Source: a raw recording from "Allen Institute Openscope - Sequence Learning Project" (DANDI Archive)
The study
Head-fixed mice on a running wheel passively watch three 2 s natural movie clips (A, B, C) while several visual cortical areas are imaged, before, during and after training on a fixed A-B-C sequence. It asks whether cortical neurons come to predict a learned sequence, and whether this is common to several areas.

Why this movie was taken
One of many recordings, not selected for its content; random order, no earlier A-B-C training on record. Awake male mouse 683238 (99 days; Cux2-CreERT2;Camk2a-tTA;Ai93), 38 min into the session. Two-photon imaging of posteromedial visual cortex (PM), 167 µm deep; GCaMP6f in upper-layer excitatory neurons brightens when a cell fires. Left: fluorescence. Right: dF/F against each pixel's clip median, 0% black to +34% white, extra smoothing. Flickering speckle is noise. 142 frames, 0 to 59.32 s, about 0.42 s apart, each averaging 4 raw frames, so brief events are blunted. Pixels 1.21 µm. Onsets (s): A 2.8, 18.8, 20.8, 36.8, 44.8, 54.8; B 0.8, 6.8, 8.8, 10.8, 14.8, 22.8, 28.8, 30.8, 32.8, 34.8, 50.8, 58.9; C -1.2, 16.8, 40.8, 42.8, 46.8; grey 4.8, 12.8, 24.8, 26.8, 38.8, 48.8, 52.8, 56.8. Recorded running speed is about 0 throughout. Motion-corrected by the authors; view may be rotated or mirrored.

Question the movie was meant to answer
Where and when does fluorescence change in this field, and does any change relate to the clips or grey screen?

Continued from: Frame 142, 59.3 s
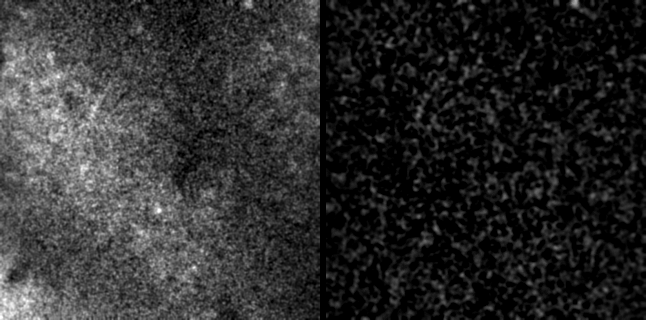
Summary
Upper-layer excitatory neurons in PM fire sparsely here. Each burst admits calcium that GCaMP6f reports with a fast rise and slower decay. Usually a few sources were active while the neuropil stayed within about 2% of baseline. Three relations recurred. A neuron cut by the field edge fired in every grey stretch (4.6-6.7, 13.0-15.1, 26.1-28.6, 39.5-41.2, 50.5-51.3, 54.7-55.1 and 57.6-58.9 s). One ring-like neuron, at a single position all minute, burst late in B (8.4, 12.2, 16.4, 24.4, 30.3, 34.1 and 36.6 s) and as C ended (0.8, 18.9, 42.9 and 45.0 s). A neuropil-band soma fired in A (19.4, 21.9, 37.4, 45.4 and 56.4 s). Another soma (12.6, 30.7 and 36.6 s, weaker elsewhere) and a small source beside the ring-like neuron also favoured the end of B. A further source rose in two Cs, at 42.1 and 43.8 s, then failed near 48 s.

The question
This movie answers the question largely. Changes are local, brief and scattered, and several relate to what was shown. The edge-cut neuron fired in all eight grey presentations, after A, B or C, with onset from about the switch to 1.9 s later, so grey seems to permit firing rather than time it. The ring-like neuron rose afresh 1.1 to 1.6 s into seven of eleven full Bs, and fired at the end of four of five Cs; it started no burst in grey. The neuropil-band soma fired in five of six full As. Shuffling the stimulus order reproduced each grey, late-B and A relation in fewer than 1 in 1,000 orders, though cells and time windows were chosen after viewing. A second recording of this field two days later, after training, showed the late-B and A preferences again at the matching positions. Weaker sources remain uncertain, and prediction is untested.

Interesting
First, the ring-like neuron responds at two clip moments, late B and the end of C. Elsewhere, AM and PM neurons average about six preferred segments of a longer movie [PMC10619982], so shared visual features are likely. The late-B response recurred two days later but the end-of-C response did not. Confidence is high for late B, moderate for C. Many repeats with eye tracking and receptive-field mapping would test it.

Second, the edge-cut neuron's variable delay in grey could mean that clips suppress it and grey releases it, with ongoing cortical activity setting the timing. I am fairly sure of the grey link and unsure of the mechanism. Luminance-matched static images and voltage or inhibitory recordings would test it.

Third, failures are informative but ambiguous. The ring-like neuron skipped the Bs of 8.8 and 30.8 s, which began while its previous burst was clearing, and that of 50.8 s, which did not. After-effects of spiking or changing arousal could contribute. Silence is also not proof: in this mouse line, under population imaging, most single spikes go undetected [PMC8060029]. Cell-attached recording with pupil tracking would separate these.

